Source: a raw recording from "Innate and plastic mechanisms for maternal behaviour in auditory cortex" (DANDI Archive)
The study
Virgin female mice can learn to retrieve isolated pups while co-housed with a mother and litter. The authors imaged calcium in excitatory or inhibitory neurons of the auditory cortex of female mice during pure tones, pup calls and calls morphed in tempo, to ask how much of the cortex's sensitivity to pup calls is innate and how experience and oxytocin shape it.

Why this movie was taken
It is one of many recordings. This pup-naive virgin was never co-housed with pups; she is a control for hearing the sounds under the microscope on three consecutive days, and this is day 3. Two-photon imaging in vivo shows a calcium indicator (not named) in excitatory neurons; a cell brightens as calcium rises with firing. Pure tones in half-octave steps were played, but their times are not stored. One grey panel, 228 frames about 0.26 s apart (58.11 s), cut from a longer recording (raw frames 482-715 of 910). Each frame is a running mean of 7 frames (1.8 s) with spatial smoothing, so brief events are blurred in time; flickering grain is photon noise. Contrast is fixed; motion and bleaching are uncorrected. Scale is not recorded; orientation is uncertain.

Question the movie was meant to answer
Which excitatory neurons, if any, change in brightness while tones are played to a naive animal on the third imaging day?

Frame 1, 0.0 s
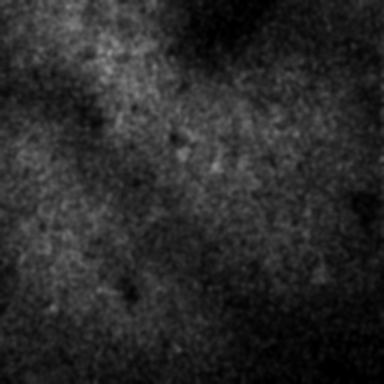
The excitatory neurons of this auditory cortex sit in a mesh of their own dendrites and axons, the neuropil, whose pooled indicator gives the diffuse glow between cells. When a neuron fires, calcium enters through voltage-gated channels, binds the indicator and brightens the soma; the signal then falls over perhaps a second or so as calcium is pumped out and unbinds. In auditory cortex generally, tones drive sparse subsets of neurons through thalamic and local excitation, trimmed by inhibition, and many cells stay silent. This animal has never lived with pups, so any response here would reflect ordinary hearing, perhaps altered by two earlier days of the same sounds, rather than maternal experience.

At the start the population looks mostly quiet. Only a few compact cell-sized bodies stand out modestly from the neuropil: two near the centre, one with a short process that may be a dendrite, and a fainter, triangular, pyramidal-looking one off toward the far side. One frame cannot separate recent firing from high resting indicator in these cells. The broad dark bands are probably shadows of surface vessels, and the small dark holes are probably vessels in cross-section or unlabelled cells, so silence there would mean little about neurons.

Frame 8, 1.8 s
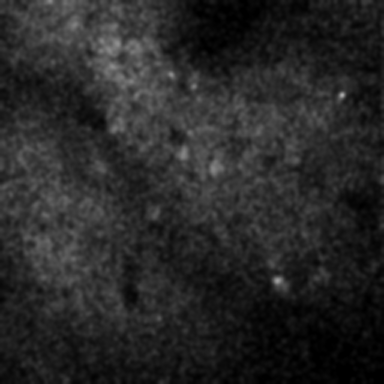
A compact neuron beside the triangular cell probably fires and is the first clear calcium event. Its signal starts to climb at about 0.5 s and has roughly tripled by 1.8 s; spread over 1.8 s by the averaging, such a ramp could hide an almost abrupt influx of calcium. The triangular cell and a thin upward process, probably its apical dendrite, brighten slightly together near 1.0 s and then fade, as a small burst spreading from soma into dendrite might do.

Several points smaller than somata also sharpen by 1.5–1.8 s near the upper vessel shadow and farther out. They may be short lengths of dendrite or axonal boutons loading calcium. The tissue around these events hardly changes: it moves sideways by less than a tenth of a soma's width, and the dark, unlabelled holes stay in place and flicker only as photon noise would. A slight settling of the brain in the first second cannot be excluded, but would not brighten one cell so strongly. The two central neurons persist, one a little brighter.

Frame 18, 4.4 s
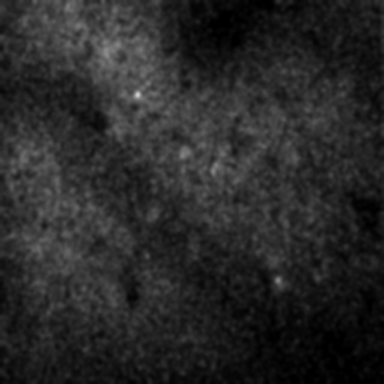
The compact neuron beside the triangular cell now shows the slow decline expected as pumps clear calcium. It peaks at about 2.0 s, holds a shoulder near 3.5 s and at 4.4 s still keeps roughly half of its rise. A single brief burst would leave a smooth fall, so the shoulder suggests that some spikes continued, although photon noise could contribute. The points farther out and near the upper vessel shadow fade over the same seconds.

A new point brightens in the upper neuropil, faint by about 3.8 s and sharp by 4.4 s. It is too small for a soma, so it is probably a piece of dendrite or a bouton in which calcium is rising. The dark hole beside the central neurons stays in place, varying no more than photon noise allows, and nothing else shows the tissue changing depth. One central neuron persists with little change while the other is slightly dimmer, so neither shows a clear burst. Nothing here can be tied to a tone.

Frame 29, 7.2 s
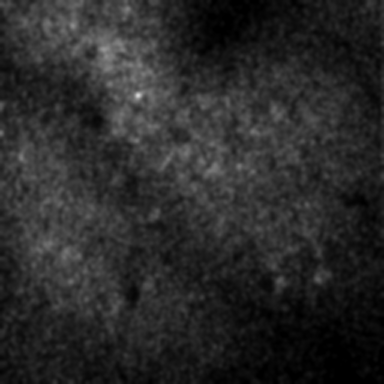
The bright point in the upper neuropil is probably a calcium transient in a small structure, such as a dendritic segment or bouton. It peaks at about 5.6 s and has lost most of its rise by 7.2 s. Its rise and fall look nearly equal, but the 1.8 s averaging imposes that: even an instantaneous influx becomes a ramp almost 2 s long, so the even shape does not argue against calcium. Here the fall is slightly slower than the rise, and a weak tail remains, as gradual clearance would leave.

Nearby, a thin process, probably a dendrite or axon, appears beside the central neurons by 6.7–7.2 s. On the far side the compact neuron strengthens a little again, and the triangular cell and its upward process begin to brighten, so a second event may be starting there. The pattern of dim somata and dark holes in the neuropil is unchanged, which favours local activity over a moving focal plane.

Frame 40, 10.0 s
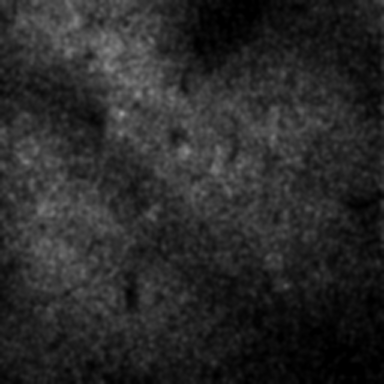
The triangular far-side neuron gives a clear firing episode. Its soma and a thin upward process, probably its apical dendrite, brighten together, peak at about 8.2 s and halve within about 1.0 s. Spikes that back-propagate into the dendrite would light both at once; in other mouse cortex, apical trunk signals are tightly coupled to somatic ones (PMC6974354). The cell almost vanishes by 10.0 s because its resting glow is only modestly above the dark background, as it was at 6 s.

Small structures also take turns. The thin process beside the central neurons peaks near 7.9 s, one neuropil point near 8.2 s and another at about 9.2 s, while the first point dims. Each brightens and fades in one fixed place, so these are probably separate calcium transients in dendrites or boutons. The neuropil pattern behind them is unchanged, and the dark hole beside the central neurons varies only within photon noise. Across the vessel shadow, a faint ring-like soma, dim over its indicator-poor nucleus, starts to show by 10.0 s.

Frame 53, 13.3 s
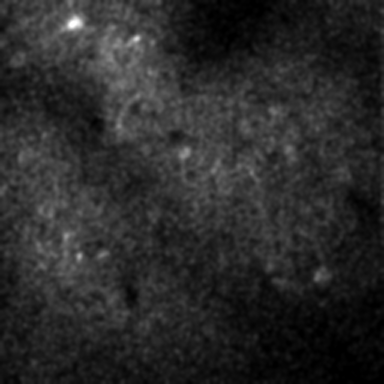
The brightest neuron so far probably fires strongly in the upper neuropil near the vessel shadow. A dim soma already lay there; it brightens from about 10.3 s, peaks near 11.8 s and is falling by 13.3 s. A sideways dendrite lights with the soma and fades with it, as back-propagating spikes would produce. The core is too bright to follow near the peak, so the timing comes from its edges and dendrite.

Two dimmer cell bodies brighten in the same seconds: a near neighbour and a round cell far away within the vessel shadow, both peaking at about 12.5–13 s. Three separated neurons rising together suggest shared input or a common change of state, whether sound or spontaneous. Across the shadow, a ring-like soma has its own event near 11.3 s. The triangular far-side neuron rises again from about 12.5 s, and a cluster of small points across the shadow starts to brighten by 13.3 s. One central neuron persists with little change, and the neuropil pattern holds still throughout.

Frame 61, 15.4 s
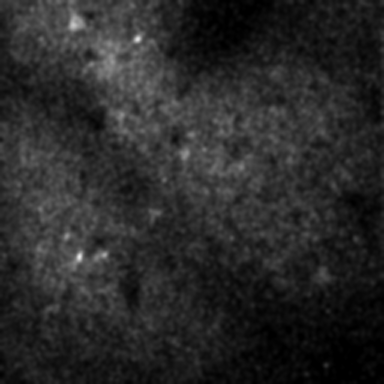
The bright upper neuron returns toward rest, as it should if pumps are clearing calcium after its burst. Its edges fade steadily to only a little above the starting glow by 15.4 s, and its side dendrite has gone dim; the outline looks broader only because the overbright core has faded to match the rest of the soma. The two cells that rose with it fade as well.

Smaller structures now carry most of the activity. A point near the bright neuron peaks at about 14.3 s. Across the vessel shadow, three neighbouring points brighten together from about 13 s; two peak near 14.1–14.6 s and fade, while the third is still rising at 15.4 s. They may be pieces of one dendrite, or boutons sharing an input. The triangular far-side neuron peaks near 13.6 s and fades slowly. A dim body within the shadow is present throughout and does not change beyond photon noise. The dark gaps keep their places, so the tissue shows no shift in depth.

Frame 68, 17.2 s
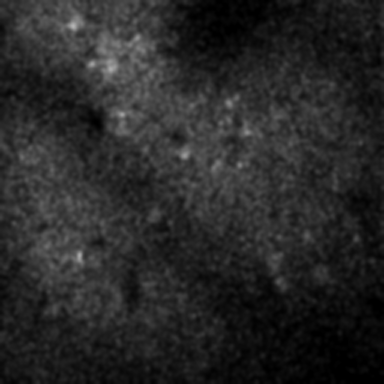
Activity is now mostly in small structures and one newly brightening cell body, while the brightest upper neuron reaches its resting glow. The last of the three points across the vessel shadow peaks near 16.1 s and is fading by 17.2 s; its companions have already dimmed. Such staggered rises and falls in fixed places are probably calcium transients in separate stretches of dendrite or in boutons.

A second, dimmer soma beside the brightest neuron brightens from about 15 s and is clear by 16.4 s, so it may be starting to fire. A point in the neuropil between it and the central neuron peaks at 16.4 s, and others beyond the central neuron emerge from about 16.4 s, strongest near 16.9 s or still rising. Shared local input could raise calcium in neighbouring dendrites. The two cells that brightened with the bright neuron near 12 s are also at rest, which fits their having shared that episode. The central neuron and the neuropil pattern hold steady, so these changes are unlikely to come from a moving focal plane.

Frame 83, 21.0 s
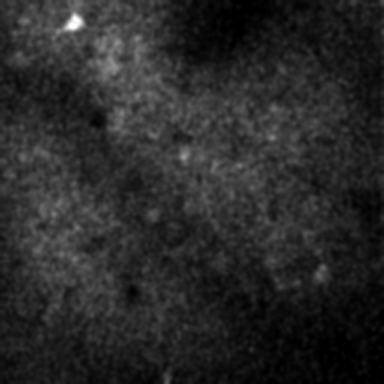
The bright upper neuron, the same cell that peaked near 11.8 s, probably fires again in two steps. It brightens from about 18.2 s to a first peak at 19.7 s, dips at 20.5 s and is climbing again with its side dendrite at 21.0 s. The dip and recovery suit two bursts, the second adding calcium before the first is cleared. Its near neighbour and the distant round cell within the vessel shadow brighten again near 19 s, repeating their earlier shared rise; a common input or change of state would explain the repeat better than chance.

Beside the bright neuron, the second upper soma peaks at about 18.9 s with a point near it at 18.7 s, so that point may belong to its dendrite; both fade by 21.0 s. On the far side, the triangular neuron brightens to near its peak at 21.0 s. The central neuron and the dark holes vary no more than photon noise, so the tissue gives no sign of shifting in depth.

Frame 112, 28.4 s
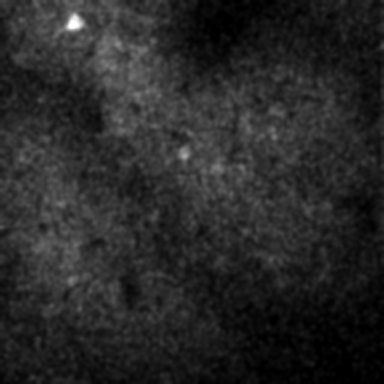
The brightest pyramidal neuron probably fires hard at the start of this interval and then clears calcium slowly. Its core stays too bright to read, but its edges and side dendrite are not: they peak near 22.3 s, and the edges have lost about half their rise by 28.4 s. The dendrite brightens again briefly near 25.6 s, so smaller bursts may be prolonging the fall. Heavy indicator expression may help to keep the core bright, but cannot explain that decline.

The two cells that share its episodes are active too. Its near neighbour brightens at about 22 s and fades slowly, while the distant round cell in the vessel shadow builds to a peak at 24.6 s and then dims. On the far side, the triangular neuron fades from its peak near 21.2 s to rest by about 25 s. The central neuron's partner strengthens slightly near 25.9 s, but only a little beyond photon noise. The vessel-like hole stays the same size, and no tone times exist to link any of this to sound.

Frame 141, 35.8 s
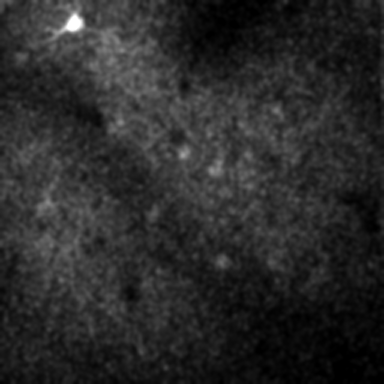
The brightest pyramidal neuron falls to rest and then fires again, the strongest evidence of firing so far. Its soma nearly merges with the neuropil by 34.6 s, then turns intense by 35.8 s with several dendrites lit along with it. A spike burst that back-propagates would load soma and dendrites together. In the same step, its near neighbour and the distant round cell in the vessel shadow brighten too, so the three cells probably receive a common drive, sensory or internal. A focal shift would have altered the neuropil everywhere, but the pattern of holes and dim somata is unchanged.

The central neuron's partner has its own clear event. It rises from about 31.2 s, peaks at 32.8 s and halves within about 1.3 s, keeping its place while the central neuron changes little. On the far side, the triangular neuron and its upward process brighten together and peak near 31.7 s, another soma-and-dendrite episode. These events come at different times from the bright neuron's jump, and without tone times none can be called sound-driven.

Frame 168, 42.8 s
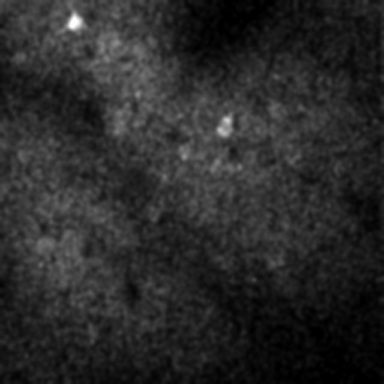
An excitatory neuron beyond the two central cells begins an abrupt firing episode. Its soma is indistinguishable from the neuropil at 41.5 s but bright by 42.8 s, with a short stub that may be the base of its apical dendrite. A rise this steep despite the averaging suits calcium entering during a spike burst, and the central neuron and neuropil pattern change little.

The brightest pyramidal neuron peaks at about 36.4 s and then declines: its edges have lost most of their rise by 42.8 s, although its core remains intense. A pause in the fall near 40–41.5 s suggests further spikes. The distant round cell in the vessel shadow peaks with it at 36.1 s and fades; the near neighbour stays active longer. The central neuron's partner has another event, peaking near 37–38 s, and is faint by about 42 s. A point in the upper neuropil, where one lit up near 5.6 s, brightens again at about 40–41 s and then fades, so it is probably a recurrently active dendrite or bouton.

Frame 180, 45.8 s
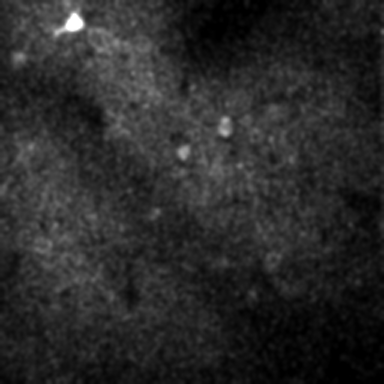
The neuron beyond the two central cells completes a firing episode that rises and decays as calcium should. Its soma and short stub brighten together to a peak near 44.0 s and lose half their rise in about 1.5 s, keeping the same two-lobed outline. Corrected for the averaging, the fall fits clearance with a time constant of about 1.8 s; in other mouse cortex, common calcium indicators halve in a few tenths of a second to about 2 s (PMC4177405). A second, touching cell remains possible for the upper lobe.

The brightest pyramidal neuron fires again meanwhile. Its edges reach a low at about 43.2 s and peak near 45.1 s as its side dendrite lights up, and its near neighbour rises with it. The distant round cell joins only weakly this time. The persistent central neuron brightens modestly by 45.6 s, which may be a small transient of its own. These are separate increases in fixed cells, while the surrounding neuropil keeps its pattern, so a depth shift is not needed. Without tone times, these events could be spontaneous or sound-driven.

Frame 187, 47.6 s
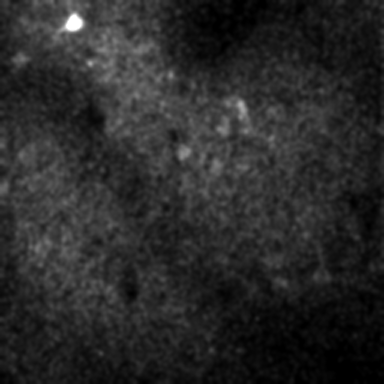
As the neuron beyond the two central cells clears its calcium, an elongated, curved structure next to it starts an event of its own. The first cell's two lobes fade to a faint patch but stay somewhat above their starting glow, the tail expected of clearance. The curved structure, a thick dendrite or the edge of a soma, emerges from about 46.6 s and is clear by 47.1–47.6 s. Its rise spans little more than the averaging window, so the calcium influx was probably quick.

At the same time, the triangular far-side neuron and its thin upward process brighten together again, in the same place as before, so this is probably another burst spreading into its apical dendrite. The brightest neuron and its side dendrite fade from their peak near 45 s, while its near neighbour peaks slightly later, at about 46.3 s, and then dims. The persistent central neuron dims modestly. The holes and dim somata of the neuropil stay where they were, so the turnover reflects different cells becoming active rather than a new depth.

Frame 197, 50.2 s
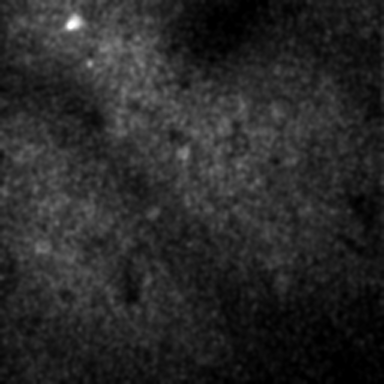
Several short events overlap here, and each looks like calcium entering and being cleared in a fixed structure. The curved structure beyond the central cells peaks near 47.9 s and is mostly gone by 50.2 s. Two points at its ends peak near 48.4–48.6 s; the same two spots lit together near 17 s, so they are probably parts of recurrently active dendrites. A separate point beside the brightest pyramidal neuron climbs steeply to a peak at 48.9 s and has lost most of its signal by 50.2 s, a new transient in a dendrite or bouton.

The triangular far-side neuron and its upward process peak near 48.4 s and fade together over the next second or so, as clearance would produce. The brightest pyramidal neuron continues its long fall, its side dendrite now dim and its core shrinking only because it is less overbright. The persistent central neuron changes little, and the gap beside it varies within photon noise. The tissue therefore shows no slide in depth, and clearance accounts for the losses.

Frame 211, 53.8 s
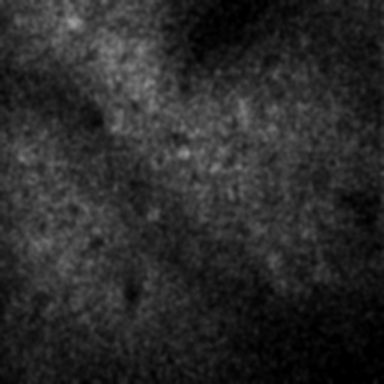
The brightest pyramidal neuron falls back to rest again, and the smooth decline suits calcium being pumped out after repeated firing. Its intense core at 50.2 s dims through 52.0 s and is only modestly above the neuropil by 53.8 s, while the soma stays in place. Its near neighbour and the distant round cell in the vessel shadow are also at or near rest, so all three are quiet together, as they were active together. The low resting glow means heavy expression alone cannot explain the earlier brightness.

The point beside this neuron is nearly gone by 50.7 s. A thin upright process becomes visible by 53.8 s exactly where the curved structure lit near 47.9 s, so that structure is probably starting another event. The persistent central neuron hardly changes, and the neuropil around it keeps the same holes and dim somata; faint ring-like textures there do not exceed photon noise. No cell shows a completed new burst.

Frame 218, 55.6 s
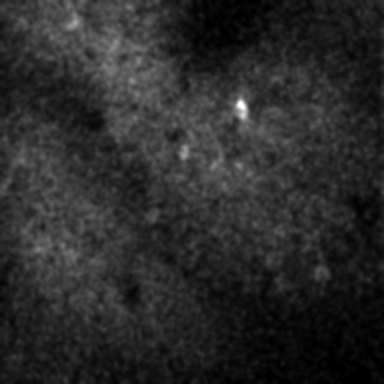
The structure that lit near 47.9 s fires a second, stronger episode and now looks like a compact cell body. Its signal climbs from about 53.6 s, is intense by 54.8–55.0 s, peaks near 55.3 s and is still close to that level at 55.6 s. The ramp lasts about as long as the averaging window, so calcium probably entered almost at once, as during a spike burst. The same elongated outline in both episodes suggests one soma seen edge-on, although a thick dendritic trunk is possible.

The triangular far-side neuron and its upward process brighten together again and peak near 55.1 s, almost in step with this cell, as they did near 48 s. Two coincidences could reflect shared input or chance. The central neuron varies only within photon noise, and the dark holes and dim somata do not move. The neuropil therefore gives no reason to invoke a depth change, but no decay has yet appeared to test clearance.

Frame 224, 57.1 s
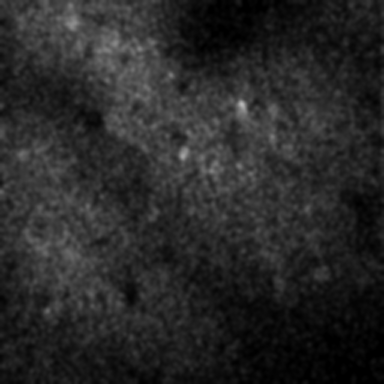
The compact upper neuron now shows the decay that calcium clearance predicts. From its peak near 55.3 s it loses half its rise in about 1.5 s, and by 57.1 s only a modest glow remains, in the same place and with the same elongated outline. Corrected for the averaging, a nearly instantaneous rise followed by clearance over about 2 s describes the whole event, much like the 44.0 s episode in the neuron beyond the central cells. This makes a spike burst the likeliest cause, although no electrical recording confirms it.

The triangular far-side neuron fades with its upward process over the same seconds, as clearance would also produce. The central neuron stays about as bright as before, so the tissue as a whole is not dimming. The neuropil keeps its pattern; small gaps beside the fading soma and a faint forked process beyond the central neuron are too weak to separate from photon noise. The brightest pyramidal neuron remains at rest.

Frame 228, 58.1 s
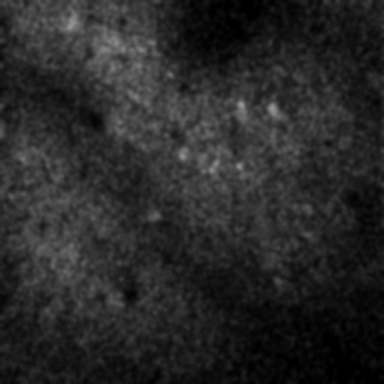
An excitatory neuron beyond the compact upper cell probably begins a calcium transient just as the movie ends. A dim soma, little above the neuropil, has marked the site; in the last frame it brightens sharply, with a short side extension that may be a dendrite. A jump in one step despite the averaging means that the newest 0.26 s of data must be far brighter than before, as a strong spike burst would make it. Nothing else in the tissue jumps with it, so a brief movement is unlikely, but no decay is recorded to test clearance.

The compact upper neuron keeps dimming toward a faint tail, consistent with calcium being pumped out. The triangular far-side neuron also returns toward rest, and the brightest pyramidal neuron stays quiet.

Overall, a small set of neurons probably fires, some repeatedly and some together, while most of the tissue shows no clear transient. Without tone times, none can be called sound-driven.

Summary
Excitatory neurons of the auditory cortex brighten when spikes admit calcium, then dim as pumps clear it. Here most of the tissue shows no clear firing, while about ten cell bodies and several smaller structures brighten and fade in fixed places. The brightest pyramidal neuron has repeated episodes, peaking near 11.8, 19.7, 22.3, 36.4 and 45.1 s with its side dendrite, and is at rest near 34.6 s and from about 52 s. A near neighbour and a distant round cell in the vessel shadow rise and fall with it. A triangular far-side neuron and its upward process brighten together repeatedly, near 8.2, 31.7, 48.4 and 55.1 s among others. The central neuron's partner peaks at 32.8 s and again near 37–38 s, the cell beyond them at 44.0 s, and a compact upper cell near 47.9 and 55.3 s. The focal plane is essentially stable: the neuropil's pattern of holes and dim somata is as similar across 50 s as across 2 s, and sideways movement stays under a tenth of a soma's width. Small depth changes cannot be excluded, but the turnover is better explained by calcium, with photon noise behind the faintest textures.

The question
Largely answered for brightness. The cells that change are the brightest pyramidal neuron and its two partners in timing, the triangular far-side neuron and the compact cell beside it (2.0 s), the central neuron's partner, the cell at 44.0 s, the compact upper cell, a second upper soma (18.9 s), a ring-like soma across the shadow (11.3 s) and a cell that jumps at 58.1 s. Rapid rises followed by falls that halve in about 1–1.5 s make firing the likeliest cause for the isolated events. No spikes were recorded to prove it. In awake rats, a sound strongly drives under 5% of auditory cortical neurons at any instant (PMC2214813), so few active cells is unsurprising. Without tone times, no change can be called sound-driven, and one day in one animal cannot show an effect of repeated exposure.

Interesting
1. Three separated cells, led by the brightest neuron, share their episodes (correlations about 0.86 and 0.79 with it), far more than their own traces do when shifted in time. They may share tone preference, synaptic input or a change of arousal; spontaneous correlated groups are known in mouse auditory cortex (PMC6968873). Confidence in the co-activity is high, in its cause low. Stored tone times with pupil or movement recording would separate these.

2. The triangular neuron's soma and upward process light together many times. Spikes back-propagating into the apical dendrite would do this, as would strong dendritic input that drives the soma. Confidence in the shared timing is high, in its direction low. Faster imaging of both compartments would show which leads.

3. The compact upper cell and the triangular neuron brighten almost together near 48 and 55 s. They may share an input, but the triangular neuron also fires without it, so chance is possible. Confidence is low. Repeated tones with known times would test whether they share tuning.

